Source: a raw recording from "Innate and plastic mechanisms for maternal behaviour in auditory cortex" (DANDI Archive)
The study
Pups away from the nest emit ultrasonic distress calls, and virgin females can learn to retrieve them while co-housed with a mother and litter. The authors imaged calcium in excitatory or inhibitory neurons of female auditory cortex during pure tones, pup calls and calls morphed faster or slower, to ask how much call sensitivity is innate and how experience and oxytocin shape it.

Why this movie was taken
It is one of many unedited recordings, not chosen for what it shows. Mouse NV21 (C57BL/6), a co-housed virgin tested for retrieval every 12 h, was imaged in vivo when she had just begun to retrieve; this animal's other stages are naive baseline and 24 h after first retrieval. Two-photon imaging, one grey panel: a calcium indicator (type not recorded) in excitatory neurons, brighter as calcium rises with firing. Pup calls were played; sound times are not stored. Clip 0 to 59.14 s, 232 frames at about 3.9 per second, from raw frames 375-608 of 1220. Running mean of 3 frames (0.8 s) blurs fast changes; 0.6 px smoothing, fixed contrast, gamma 0.7. No motion or bleaching correction; scale not recorded; orientation may be rotated or mirrored.

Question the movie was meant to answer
Do excitatory neurons change in brightness while pup calls are played, and if so which cells and when?

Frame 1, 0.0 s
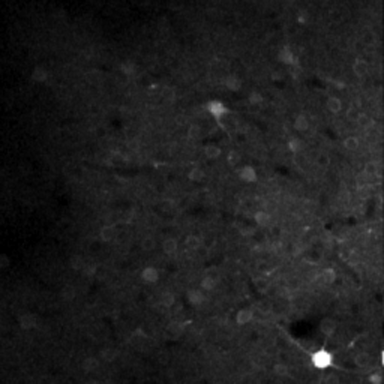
The tissue is a living sheet of auditory cortex whose excitatory neurons, mostly pyramidal cells, carry a calcium indicator. When such a neuron spikes, voltage-gated channels admit calcium, the indicator brightens within a fraction of a second, and the signal then fades over one to several seconds, depending on the indicator and the burst, as pumps and buffers clear the calcium. Sound reaches these cells through the thalamus and local excitatory connections, while inhibitory neurons, unlabelled here, limit which cells fire and for how long. In other work, auditory cortex responds sparsely (PMC5830453), so a pup call should recruit only a subset. The experiment asks which cells those are in a virgin that has just begun retrieving.

At this moment most of the population looks quiet. Many somata are faint rings, with indicator in the cytoplasm and little in the nucleus, set in a dim neuropil of dendrites and axons; dark gaps are probably blood vessels. Several cells look filled, perhaps because indicator has entered the nucleus, which in other work can go with weaker responses (PMC9699699), or because the optical section grazes the soma. One neuron beside the large dark gap is saturated, dendrites included, and another in the upper field is moderately bright with a visible process. High expression, sustained firing or poor health could each explain that, and one frame cannot separate them. The saturated soma could hide further calcium rises.

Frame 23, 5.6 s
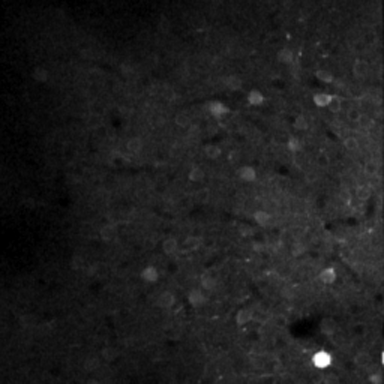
A small set of neurons has just fired nearly together, after a weaker stir early on. Near 1.5 s the soma above the large dark gap, a filled soma in the lower field and one of a touching upper pair each rise slightly and fall within about a second. Then, between about 4.6 and 5.6 s, two upper somata brighten sharply; one is that paired cell, barely distinguishable before, which now shows a process too. A cell just above it and the one above the large dark gap also rise, while most ringed neighbours stay dim, which argues against a focus shift. Such sparse, near-synchronous calcium entry, probably from spike bursts, would suit shared input such as a pup call, but spontaneous cortical activity could do the same, and no sound times exist to decide. A short process near the dark vessel-like gaps flares at 4.6 s and has mostly faded by 5.6 s, so it preceded the somata.

Meanwhile the bright upper neuron dims and loses its visible process over several seconds, and the saturated cell's dendrites fade within about 2 to 3 s. High expression alone therefore does not explain these two cells: both were probably clearing calcium from earlier firing, although the saturated soma itself remains unreadable.

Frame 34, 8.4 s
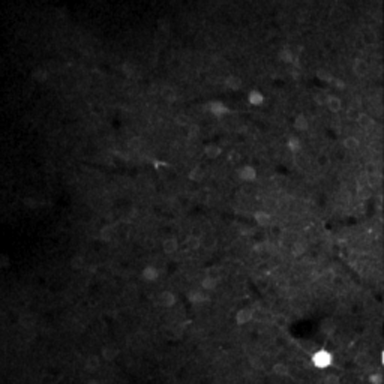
The neurons that fired together are now recovering on different schedules, so the burst was shared but its aftermath is not. The upper soma that had emerged from near-invisibility loses its process and sinks back to a faint outline by about 7.9 s, and the cells above it and above the large dark gap fade too. A ringed neighbour touching the first stays visible, which favours calcium clearance over loss of focus. The other upper neuron instead climbs until about 6.1 to 6.7 s, when a thin process briefly lights up, and remains bright at 8.4 s. It probably fired longer or again, although slower calcium clearance could also prolong its signal.

Activity also moves elsewhere: the saturated cell's dendrites brighten again from about 7.2 s, implying renewed firing that its soma cannot show. At 7.9 to 8.4 s a short branched process lights beside a vessel-like gap, without a visible soma; it probably belongs to a dendrite of an out-of-plane neuron. This staggering could reflect successive sounds or ongoing spontaneous activity.

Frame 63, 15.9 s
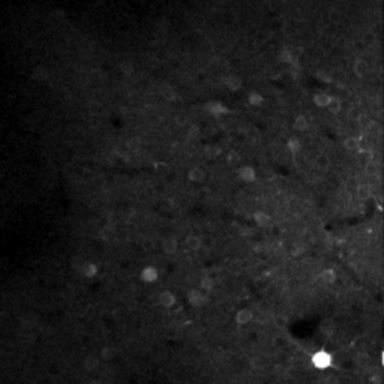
Activity passes to a new neuron and then returns to the group that fired near 5.6 s. From 10.5 to 11.0 s a filled soma in the lower field brightens steeply and thin processes light up around it, so calcium probably entered both soma and dendrites during a spike burst. The saturated cell's dendrites brighten at the same time, suggesting shared input or coincidence. The processes are nearly gone by 12.3 s, but the soma rises a second time from about 12.3 to 12.8 s, probably with a further burst, before it declines; it is still above its starting level at 15.9 s. In other work somatic calcium signals also rise and decay more slowly than dendritic ones (PMC6974354), probably because thin branches have more membrane per volume and buffer calcium differently; a filled nucleus may prolong the somatic signal further.

Meanwhile the upper neuron that stayed bright declines. From about 14.3 to 15.1 s three members of the earlier group brighten again together: the soma touching a ringed upper neighbour, the cell just above it and the cell above the large dark gap. Lower somata also rise, and by 15.9 s another beside the filled lower cell emerges. Re-use of the same cells suggests that they share an input, whether different calls or spontaneous network activity.

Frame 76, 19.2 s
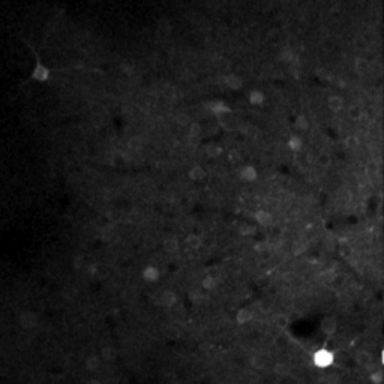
A previously quiet neuron at the sparse, dim edge of the field has just started firing. Its soma is only a faint patch until about 18.4 s, appears by 18.7 s, and by 19.2 s is angular and bright, with at least two long processes lit. Calcium therefore rose in soma and dendrites within about a second, probably during a spike burst. A slight shift of the tissue from about 19.2 s may help reveal the processes, but the soma brightened before it.

A second or two earlier, the group that fired near 5.6 and 15 s was active once more: the cell above the large dark gap dims after 15.9 s, then flares at 17.4 to 17.7 s while the filled upper soma and the paired upper soma rise at the same time, more weakly. Repeated joint firing suggests a common input. The saturated cell's dendrite brightens at 18.2 to 18.7 s, so it is firing again, later than that flare and before the new neuron peaks. The filled lower soma is still slowly clearing calcium, while its neighbour has nearly faded. The population therefore fires as small groups in turn rather than all at once, which cannot separate call-driven from spontaneous firing.

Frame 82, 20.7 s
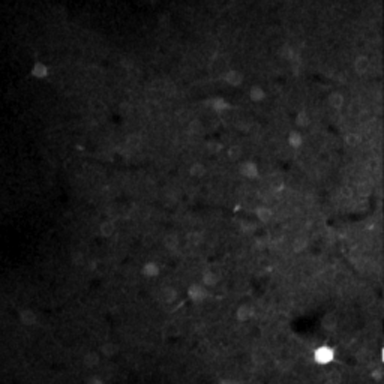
Calcium activity has moved to a new neuron in the lower field, while the edge neuron is recovering. The new cell, a faint ring at 19.2 s, brightens from about 20.2 s and lights two processes by 20.7 s; its immediate neighbours change little, so a spike burst is likelier than refocusing alone. The edge neuron loses its long processes but keeps a bright soma, consistent with faster dendritic clearance.

Before the new soma rises, a thin branched process in mid-field lights at 19.5 s, stays bright until about 20.2 s, then shrinks to a spot by 20.7 s. It runs toward a filled soma that barely brightens, so it may be a dendrite of another, out-of-plane neuron. A second short process lights nearby around 20.0 s.

The tissue is also shifting in depth, because separate vessel-like gaps join into a curve and other ringed cells appear. Some processes, and the fading of the saturated cell's dendrites, may therefore partly reflect focus.

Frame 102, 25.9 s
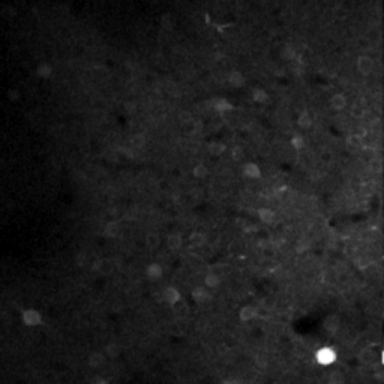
Activity moves to a new edge neuron and back to cells used earlier, while the last two recover. A soma at the sparse lateral edge, in the lower field, rises from a faint patch at about 22.5 s and is clearly bright, with short processes, by 24.1 to 25.9 s. It climbs in three steps, near 23.6, 24.8 and 26 s, so it probably fires repeatedly. The upper edge neuron meanwhile fades to a faint outline over about five seconds, so the two were active in turn. Likewise, the recently active lower neuron loses its processes and dims, while the ringed cell beside it, which had also risen near 15 s, brightens from about 23 to 24 s. A third soma touching that pair barely changes, which favours calcium changes over refocusing, although the tissue is still drifting.

Processes without visible somata also light up: a branching one in mid-field at 23.3 s, at the place of the short process that flashed near 20 s but now with a long extension, mostly faded by 25.1 s, then one at the upper margin from 25.1 s. They are probably dendrites of out-of-plane neurons. In other work, tuft calcium events rarely occur without somatic ones (PMC6974354), so the visible somata probably undercount active cells. The staggering still cannot be tied to calls.

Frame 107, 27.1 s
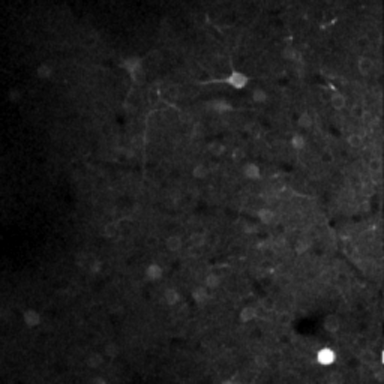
Several excitatory neurons have just fired within less than a second of one another, the most coordinated recruitment since the burst near 5 s. An upper soma, only a faint patch at 26.1 s, starts to brighten at 26.4 s and by 26.9 s is bright with processes in several directions, so calcium rose through soma and dendrites together, probably during a spike burst. From 26.6 to 27.1 s, a second soma toward the dim edge emerges with a process, a long branched process lights between the two, and short processes brighten elsewhere. Those without somata are probably dendrites of out-of-plane neurons.

Nearby somata barely change, so a focus shift is unlikely to explain the main cell, though a vessel-like gap sharpening elsewhere means drift could help reveal faint processes. Shared input, such as a call, or a spontaneous network event could recruit this group. The lower edge neuron and recently active ringed cell continue to dim, so they appear not to have joined in.

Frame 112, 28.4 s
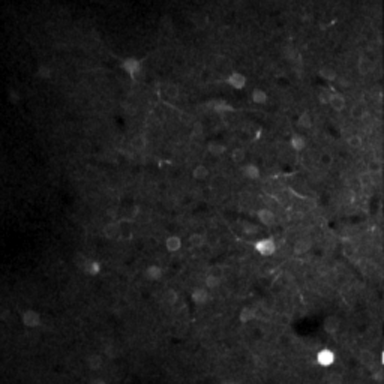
A second group of excitatory neurons has fired about 1.5 s after the last one, with largely different members. One mid-field soma, only a diffuse patch until 27.6 s, rises from 27.9 s to become the brightest cell after the saturated one, with a thin process lit by 28.4 s. A ringed soma well away from it and a small soma further toward the dim edge, the one that had emerged near 16 s, brighten from about 28.2 s on almost the same time course, although the three are far apart. Several short processes without visible somata light up too, including the short branched one beside a vessel-like gap. The 0.8 s averaging hides the exact order, so shared input is likely but not shown.

The upper neuron from the previous burst meanwhile loses most of its processes and dims, again clearing dendritic calcium before somatic calcium. Its partner toward the dim edge instead brightens and shows more processes, perhaps through renewed firing, and the lower edge neuron rises briefly near 27.9 s.

Several quiet rings also sharpen, so slight refocusing probably contributes to the fainter changes, but it would hardly explain the main soma's rise while its immediate neighbours stay dim. Successive calls or spontaneous network activity could produce such back-to-back groups.

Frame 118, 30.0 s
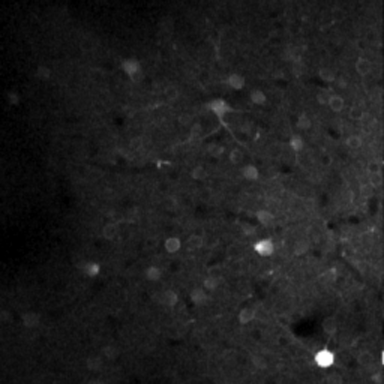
The upper neuron that was bright at the start of the recording has now fired again while the previous group begins to recover. Its soma, by 28.4 s a diffuse patch with one faint lateral process, brightens from about 28.9 s. One descending dendrite lights at 29.2 s, and a second branch stands out by 29.4 to 29.7 s, so calcium probably entered soma and dendrites during a spike burst. Because backpropagating spikes cross dendrites within milliseconds, this outward lengthening more likely reflects thin branches slowly becoming bright enough to see than a travelling wave. Neighbouring somata change little, though some rings and vessel-like gaps sharpen, so refocusing may help reveal the branches.

The saturated cell's dendrites reappear from about 29.2 s, perhaps through renewed firing at nearly the same time. The brightest mid-field soma peaks at 28.9 s and stays high but loses its thin process, and the neuron toward the dim edge loses most of its own, both consistent with faster dendritic clearance. Most isolated mid-field processes also fade by 29.7 s, but the short branched one beside a vessel-like gap stays bright to 30.0 s, so its parent neuron probably keeps firing. Shared sound input remains possible but untested here.

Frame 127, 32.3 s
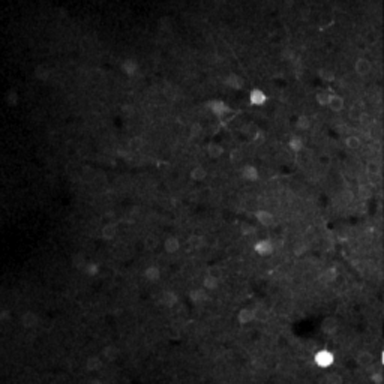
The filled upper soma that fired near 6 s now fires again and becomes the strongest activity in the upper field, while the previously active cells recover. It rises slightly by 30.7 s, is clearly bright by 31.2 s and stays high to 32.3 s, probably because of a spike burst with slow somatic clearance or continued firing. A thin process appears with it and points straight at this soma, crossing the dendrites of the neuron that fired just before. The same process lit up with the same soma at 6.1 to 6.7 s, so it is very probably this cell's own dendrite.

At about 30.5 to 31 s, the soma above the large dark gap and the paired upper soma also rise modestly, and several short processes light in mid-field and near the upper margin, so other neurons, probably some of them out of plane, were active around the same time. Some fade within about a second.

The forked upper neuron keeps a visible soma and part of its lateral and descending dendrites, and the bright mid-field soma has lost about half its signal by 32.3 s. Neighbouring somata stay similar or dim, so refocusing explains the new rise poorly. Call-driven and spontaneous firing remain inseparable.

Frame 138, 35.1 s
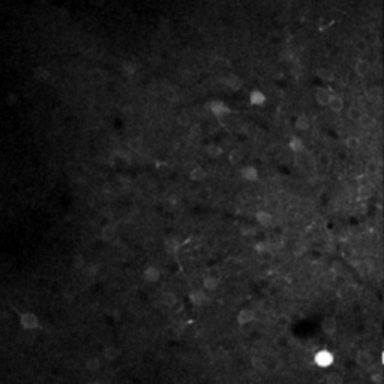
After a lull of one to two seconds dominated by calcium clearance, activity builds again, much of it in structures that have fired before. From 32.3 to 33.3 s the filled upper soma slowly dims and its crossing process fades, while the mid-field soma decays smoothly to a small remnant by 35.1 s, halving in about 3 s; a loss that smooth fits calcium clearance better than drift.

From about 33.8 s, short processes light in mid-field and lower down, among them the short branched one beside a vessel-like gap; by 34.6 s a branched cluster joins them, and by 35.1 s further fine processes appear near the vessel-like gaps. Most are probably dendrites of out-of-plane neurons. Between 34.6 and 35.1 s the lower edge neuron that was active near 26 s brightens with a process on either side, its nucleus still dark, consistent with a new spike burst. Shared input is possible, but the onsets span over a second.

The forked upper neuron still shows lateral and descending dendrites, so it may have kept firing weakly while its neighbours recovered.

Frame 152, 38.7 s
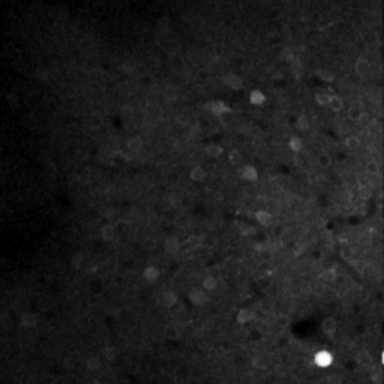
The staggered activity bursts into the most widespread event so far, and the network has then fallen quiet. From 35.1 to 35.6 s, short processes are lit together near the upper margin, beside the vessel-like gaps and in mid-field, a small mid-field soma flares, and the lower edge neuron shows a longer process. The soma of the touching upper pair that fired near 6 and 15 s brightens again with the cell just above it, but its ringed partner barely changes, favouring calcium entry over refocusing. So sharp a common onset strengthens the case for shared input, either a call or a spontaneous network event, although the earlier onsets were spread out.

Most processes fade by 36.4 to 36.9 s. The paired soma peaks near 36.4 s and dims by about 38.1 s, again consistent with slower somatic clearance. A branched mid-field process lights separately at 36.9 to 37.4 s, below a filled soma that does not flare. It is the process that lit near 20 s, so one neuron, probably out of plane, has fired twice.

By 38.7 s few processes remain. Sharper rings and rejoined vessel-like gaps indicate a slight focus shift, which may exaggerate some losses.

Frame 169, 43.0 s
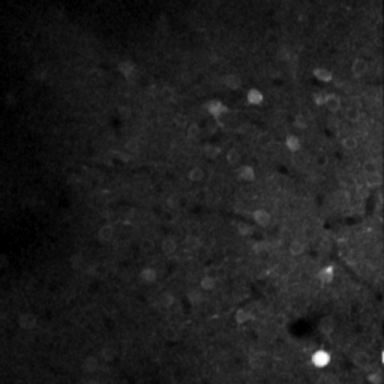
After a lull of about two seconds, the network becomes active again, once more re-using neurons that have fired before. From 40.2 s the soma above the large dark gap rises from a faint outline in two steps and reaches a plateau by about 42.5 s that still holds at 43.0 s, so it probably fires in repeated bursts rather than one. Its signal is strongest at one pole, perhaps the base of a dendrite or cytoplasm beside the nucleus.

At 41.0 s the forked upper neuron that fired near 30 s flares, lighting the same descending dendrites. They shrink to a stub by 43.0 s while its soma stays visible. Between 42.2 and 43.0 s the filled upper soma and the soma above the touching pair brighten, with the active member of that pair, and the dim-edge neuron seen near 27 s emerges faintly. Some rings sharpen elsewhere, so drift may help reveal the faintest cell.

The paired soma, its upper neighbour and the cell above the large dark gap have now risen together several times, far more often than chance alignment would give. Repeated calls could recruit the same cells, but so could spontaneously active neurons, and the onsets spread over nearly 3 s.

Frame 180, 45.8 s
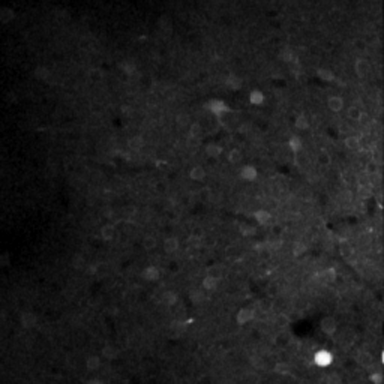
The joint firing of the upper cells peaks at about 43.5 s and then gives way to recovery and scattered processes. The filled upper soma, the touching pair's active member and the soma above it reach their maxima together, and the lower edge neuron rises weakly for a third time. The cell above the large dark gap stays bright until about 44 s, then declines steadily; its bright pole is nearly gone by 45.8 s, so calcium clearance now outweighs entry. The soma above the touching pair dims by 44.5 s, and the active member of that pair fades while its ringed partner stays clear, which argues against a general loss of focus.

A short process in the lower mid-field lights at 44.0 s and fades by 45.3 s. Another, further toward the dim edge, which was also lit near 34 s, appears at 44.5 s and is still bright at 45.8 s, and a thin one near the vessel-like gaps glows from about 44.5 to 45.3 s. With no visible somata, these are probably dendrites of out-of-plane neurons.

The upper neuron's descending dendrite lengthens again near 44.5 s without a clear somatic flare, and a dimming soma nearby shows a new process. Because the tissue is still shifting slightly, refocusing could explain both as well as weak renewed firing.

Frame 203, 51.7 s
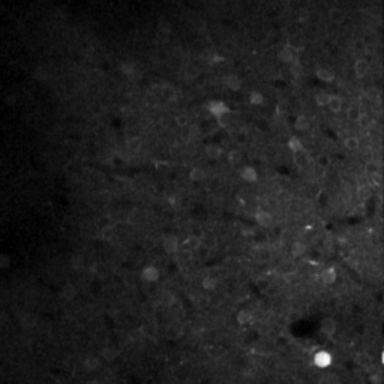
The network fires in two broad waves, with bursts in two bright neurons between them. At 47.9 s the upper neuron near the dim edge brightens and lights a process, while long thin branches appear beyond it; by 48.6 s those branches are gone and its soma is dimming, again consistent with faster dendritic clearance. In the lower field, the process already active at 45.8 s has faded and brightens again at 47.9 s beside a second one, suggesting renewed firing. Further processes light near the vessel-like gaps at 48.6 s.

Most fade by 49.7 to 50.7 s, but the forked upper neuron fires clearly at about 50.2 s, its soma rising by roughly half as its descending dendrites light. The saturated soma, which has been dimming since about 44 s and is now readable, rises at the same time, from 49.9 to 50.9 s, and then resumes its decline, so this cell is still firing in bursts and clearing calcium between them. At 51.2 to 51.7 s the second wave begins: the soma above the large dark gap brightens again, especially at one pole, along with scattered processes. The filled upper soma keeps declining. Grouped onsets suit shared input, whether call-driven or spontaneous.

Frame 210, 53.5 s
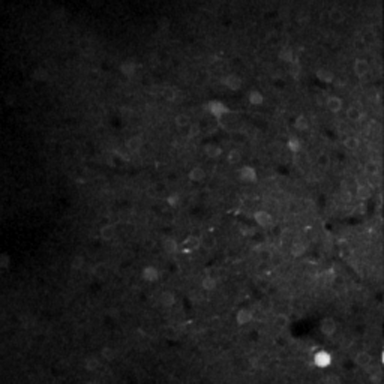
The wave that began near 51.2 s starts with the recurring upper group, moves to other neurons within about a second, then subsides. The soma above the large dark gap, the active member of the touching upper pair and the cell above it peak together at about 52.0 to 52.2 s and then dim, as they did near 6, 15 and 43 s; this burst is shorter than the one near 43 s. As they fade, a short process beside a mid-field ringed soma lights from 52.2 s and peaks near 52.7 to 53.0 s, along with a second spot and a small cluster next to a vessel-like gap. That cluster lies where the branched process lit near 20 and 37 s. These are probably dendrites of out-of-plane neurons.

The small mid-field soma that flared near 35.6 s brightens again by 52.7 s, now with a long thin process directed toward the dim edge. By 53.5 s that process is gone and the soma is dimming, which suits a brief spike burst. Refocusing may help reveal fine processes, but it explains this rapid rise and fall poorly. The shift from one group to another could reflect network spread or separate inputs.

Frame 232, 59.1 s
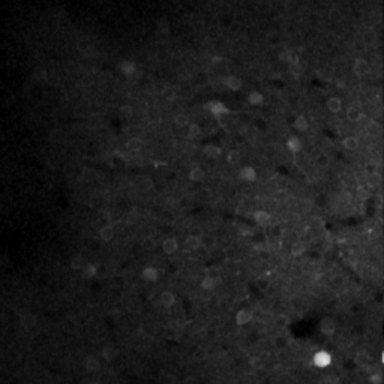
The network fires in one last widespread event and then quietens as the cells clear calcium. The soma above the large dark gap flares first, near 54.3 s, with the filled upper soma at 54.5 s. By 55.3 s the upper neuron lights its forked descending dendrite again, and the neuron near the dim edge lights its soma and short processes. An arched process between them, the branched one beside a mid-field vessel-like gap and several near the other vessel-like gaps are lit too. This broad grouping suits shared input, and every named cell in it has fired before.

Most processes fade by 56.3 to 57.3 s, but the mid-field branch dims only over about 3 s. Dendritic clearance is therefore not always fast, unless that branch kept firing. After the event the saturated soma, still declining, rises again from 57.6 to 58.4 s while the rest of the network is quiet, so it is firing on its own at that moment. A small lower soma near the dim edge, active earlier near 29 s, appears in the last frame, at 59.1 s, too late to tell firing from a focus change.

Excitatory neurons thus change brightness in sparse, overlapping groups, but without sound times none can be assigned to a pup call.

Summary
Excitatory neurons admit calcium when they spike, so the indicator brightens, then fades as pumps and buffers clear the calcium. Inhibition, unlabelled here, probably helps keep recruitment sparse. Most ringed neurons stay dim throughout, while small, overlapping groups become active. Some cells fire once or in a single episode: an edge neuron at 19.2 s, an upper neuron at 27 s, a mid-field soma at 28 s. Others recur. The paired upper soma, the cell just above it and the soma above the large dark gap rise together near 6, 15, 43 and 52 s, with partial regroupings between, and the filled upper soma joins some of these. The forked upper neuron, already bright at 0.0 s, fires again near 30, 41, 50 and 55 s. The broadest events come near 27, 28, 35 and 51 s, and the largest is at 35 s; quieter intervals between events are dominated by clearance.

Somatic signals fall by half in roughly 1 to 4 s, and dendritic signals usually vanish sooner, though one mid-field branch takes about 3 s. Focus drift, clearest near 20 to 27 s, makes some faint rises and losses uncertain.

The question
The movie answers this partly. Excitatory neurons clearly change brightness: an edge neuron lights its soma and dendrites at 19.2 s; a mid-field soma and the forked upper neuron are bright at 30.0 s; the filled upper soma, the cell above the touching pair and the soma above the large dark gap are bright at 43.0 s. Many ringed neighbours stay similar, so focus drift alone is a poor explanation. Whether pup calls caused any of it is not answered. Without sound times, grouped firing could be call-driven or spontaneous; the group onsets show no rhythm clearly beyond chance that would betray a regularly repeated sound, and similar grouped events occur in another female hearing pure tones. An effect of learning to retrieve needs the animal's other stages.

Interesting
1. The saturated neuron dims from about 44 s until its soma becomes readable, then rises at 50 and 58 s and declines again. The field as a whole does not dim, so general bleaching is unlikely; repeated bursts on a high calcium load are the better reading. In this animal's recording 24 h later, what is apparently the same cell still cycles in brightness and lights its dendrites, so it is not dying, though high expression may alter its physiology. Confidence is moderate. Lower gain and a z-stack would measure its true range.

2. A short branched mid-field process lights at least eight times, near 3, 8, 16, 29, 34, 48, 50 and 56 s. Its sharp rises fit calcium better than focus, so it is probably one out-of-plane neuron's dendrite. It tends to rise with the upper neuron near the dim edge, but also fires without it, so shared input is likelier than a shared cell. Volumetric imaging could trace its soma.

3. The group of three upper and lower cells that rises together here also tends to do so 24 h later, judging by matched positions. It may be a stable ensemble with common input. Confidence is moderate, because two of the three lie close together. Recording sound times would show whether pup calls recruit it, and silent periods whether it also fires spontaneously.

